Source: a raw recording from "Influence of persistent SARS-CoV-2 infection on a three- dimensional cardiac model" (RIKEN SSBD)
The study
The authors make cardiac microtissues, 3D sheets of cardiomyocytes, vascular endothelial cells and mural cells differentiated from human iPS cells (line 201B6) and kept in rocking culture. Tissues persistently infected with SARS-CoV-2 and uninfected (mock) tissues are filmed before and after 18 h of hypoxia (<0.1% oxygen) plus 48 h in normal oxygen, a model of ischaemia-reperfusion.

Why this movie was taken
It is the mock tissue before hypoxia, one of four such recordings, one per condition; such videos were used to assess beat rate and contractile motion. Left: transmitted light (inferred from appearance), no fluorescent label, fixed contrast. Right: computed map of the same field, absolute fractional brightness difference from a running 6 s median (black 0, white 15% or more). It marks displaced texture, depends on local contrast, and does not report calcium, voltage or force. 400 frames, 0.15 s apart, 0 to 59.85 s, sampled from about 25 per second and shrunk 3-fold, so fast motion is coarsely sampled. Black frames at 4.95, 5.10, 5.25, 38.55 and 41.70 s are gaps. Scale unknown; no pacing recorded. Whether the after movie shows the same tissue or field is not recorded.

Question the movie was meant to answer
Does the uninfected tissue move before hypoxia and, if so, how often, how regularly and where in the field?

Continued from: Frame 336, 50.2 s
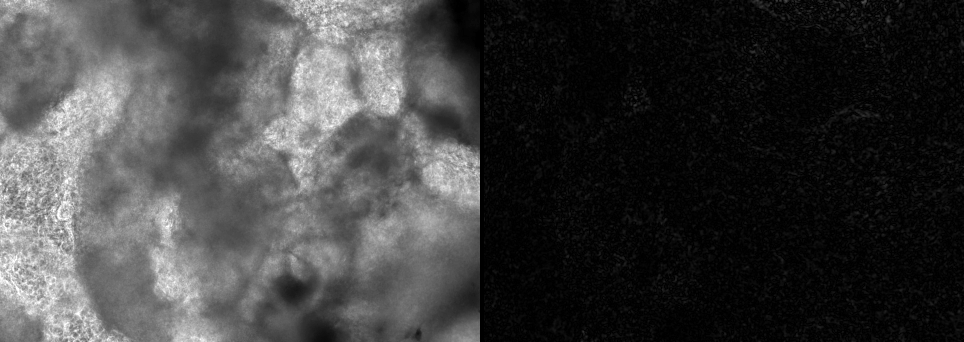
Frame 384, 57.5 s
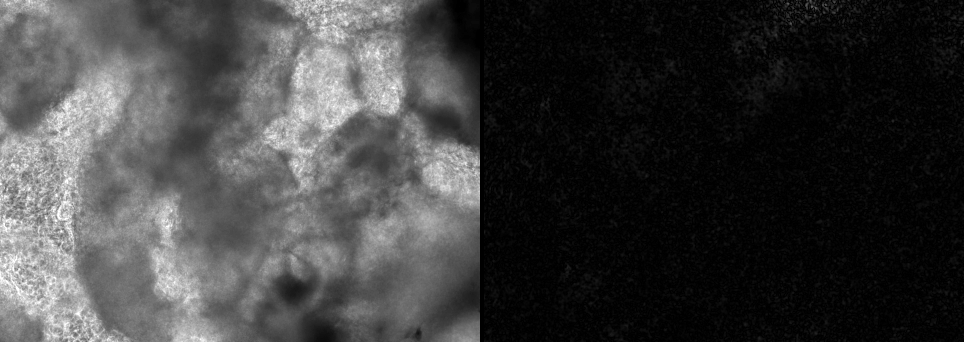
The tissue finishes relaxing after its fourth beat and stays in diastole, with no sheet-wide contraction in any view through 57.45 s. The trace along the right-hand lobe border is lost in the map's grain by 51.5 s, although the lobe creeps back a few percent further over the next seconds. All four beats have thus been followed by quiet.

From about 53.9 s a faint, diffuse signal over the upper thin tissue shifts slowly downward. It takes seconds rather than tenths of a second and does not stay with one patch of texture, so it is probably out-of-focus material drifting past rather than cardiomyocytes shortening. The fine-grained signal at the upper edge at 57.45 s is different: it appears within one view and follows the tissue texture, so it may be the start of a small tissue displacement. The lower-left patch, which led two beats, is not moving.

About 8.5 s have passed since the fourth onset, still less than the last two intervals of about 12 s, so this pause does not yet settle whether firing is regular.

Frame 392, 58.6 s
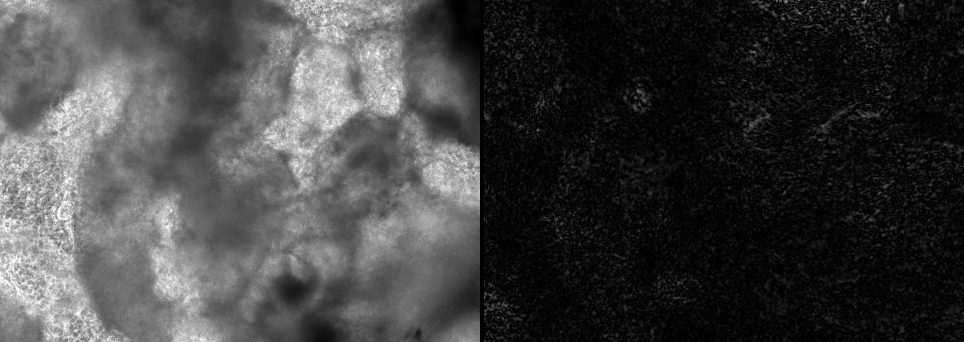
The tissue contracts a fifth time, and the motion now appears to run the other way. At 57.6 s the right-hand lobe, upper edge and border of the left thick mass are displaced while the far-left thin area is nearly still, so the weak upper-edge signal at 57.45 s was probably the onset. The whole sheet is strongly displaced by 57.9 s. By 58.2 s the right side has mostly recoiled, but the upper left and lower-left edge remain displaced; by 58.6 s only a weak trace lingers, about a tenth of the peak at the lobe border.

The left moves and recoils a little over 0.1 s late, reversing the second and fourth beats. This strengthens the idea that relaxation partly follows activation order, and suggests more than one trigger site or entry route, the upper or right one possibly outside the field. Motion is only indirect evidence: in spontaneously beating iPS-derived sheets, the order of contraction did not always match the order of electrical excitation (PMC7511828).

Sheet-wide onsets are now about 21, 12.5, 11.6 and 8.6 s apart, with no beats between them, so firing is irregular. Each interval is shorter than the last, but four intervals cannot prove a speeding trend.

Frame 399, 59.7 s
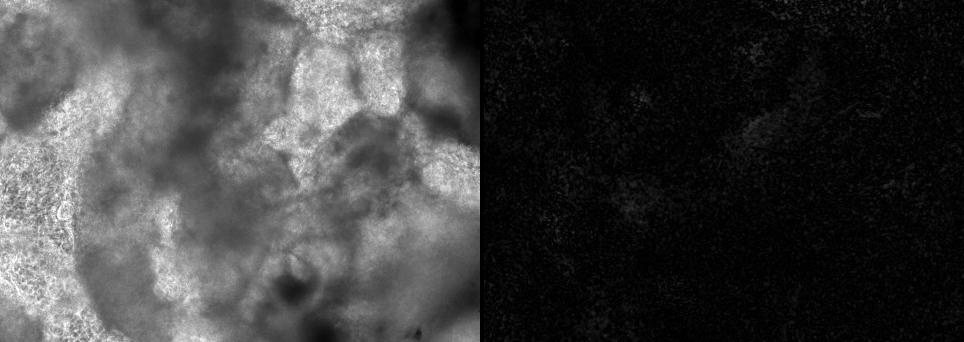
The tissue completes most of its fifth relaxation and ends the recording almost back in diastole. The residual displacement at the lower-left edge has nearly gone by 58.8 s, while the right-hand lobe fades more slowly and still holds about 5 percent of its peak shift at 59.7 s. The fast recoil and slow tail thus recur in all five beats, with similar peak displacement and no visible after-contraction, so the cardiomyocytes probably clear calcium and release crossbridges much the same way whatever the preceding interval.

The smooth patch beside the lobe spreads slowly as the sheet's texture settles, so it is probably the out-of-focus drifting material rather than sustained shortening.

This uninfected, pre-hypoxia tissue therefore does move: five sheet-wide beats in about 60 s, unevenly spaced, involving the whole field but with differing regional order. That suggests good coupling served by sparse, probably multiple triggers. The intervals shorten steadily, which hints at speeding up but could be chance.

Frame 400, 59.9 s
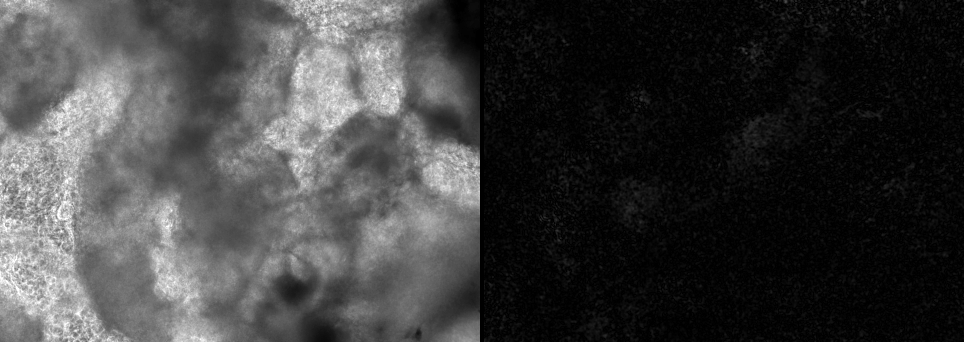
The tissue remains in diastole and the recording ends there, with no sixth contraction begun. Between 59.7 and 59.9 s the lobe border keeps only its barely detectable trace, and neither the thin lower-left patch nor the right-hand tissue, which led different beats, shows a new displacement. Only about 2.3 s have passed since the fifth onset, far less than any measured interval, so this quiet cannot show whether firing was speeding up.

The diffuse patches beside the lobe and near the left thick mass persist and shift only slightly. They do not follow sharp tissue texture or rise and fall like a beat, so they are probably still out-of-focus material rather than residual shortening.

The cardiomyocytes are therefore most likely relaxed and waiting for their next trigger. The baseline stands at five detected sheet-wide beats, loosely regular at best.

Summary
This cardiac microtissue is a sheet of iPS-derived cardiomyocytes with endothelial and mural cells. It spends most of the minute in diastole and contracts in five brief, isolated beats with no recorded pacing. Sheet-wide beats begin at about 3.8, 24.9, 37.4, 49.0 and 57.6 s. Each displaces nearly the whole field within tenths of a second, with different regions moving in different directions, and recoils quickly to less than a fifth of its peak. The thick right-hand lobe and upper tissue then creep back over several seconds. In cardiomyocytes generally, depolarisation admits calcium, the sarcoplasmic reticulum releases more, and sarcomeres shorten; gap junctions spread the excitation. The near-simultaneous motion probably reflects such coupling, though passive pulling contributes to an unknown extent. The slow creep is probably viscoelastic.

The lower-left tissue moves about half a second ahead of the second and fourth beats, whereas the left side lags slightly in the fifth and the first and third start almost together. Triggers are therefore probably sparse and arise at, or enter from, more than one place. The tissue returns close to its resting position after every beat, with no visible after-contraction or contracture.

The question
Yes, the uninfected tissue moves before hypoxia. The movie answers this clearly: displacement is near zero at 0.0 and 20.4 s, faint at the third onset (37.4 s), strong and field-wide at 49.1 s, and nearly gone by 59.9 s.

How often is answered for this minute: five beats, with none hidden in the pauses at 0.15 s sampling, apart from gaps of under a second.

How regularly is answered partly. Onset intervals of about 21, 12.5, 11.6 and 8.6 s are clearly uneven, but four intervals cannot define a long-term rhythm.

Where is answered partly: the whole field moves, with the largest shifts in the thick right-hand tissue, but passive motion is not excluded and contrast biases the map.

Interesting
1. The lower-left patch leads two beats (24.3 to 24.9 s, 48.5 to 49.1 s). The corner and the tissue around it converge, then the thin left tissue reverses as the main mass contracts. This favours local shortening inside the field, perhaps in a weakly coupled patch that excites the main mass after a delay. The lead and convergence are well supported; the electrical mechanism is not shown. Wide-field calcium or voltage imaging, with local stimulation or a cut between the regions, would test it.

2. Regional order changes: the left leads and recoils early in the second and fourth beats, and moves and recoils late in the fifth. Competing trigger sites could explain this. I am moderately confident in the order, less in the cause, because contraction order need not match electrical order in spontaneously beating iPS-derived sheets (PMC7511828). Full-rate optical mapping over many beats would show whether activation sites switch and relaxation follows them.

3. Successive intervals shorten, and missed beats do not explain it. This could mean pacemaker activity recovering, for instance during warming, or chance. Confidence is low. Longer recordings with temperature controlled, with and without a funny-current blocker such as ivabradine, would help decide.

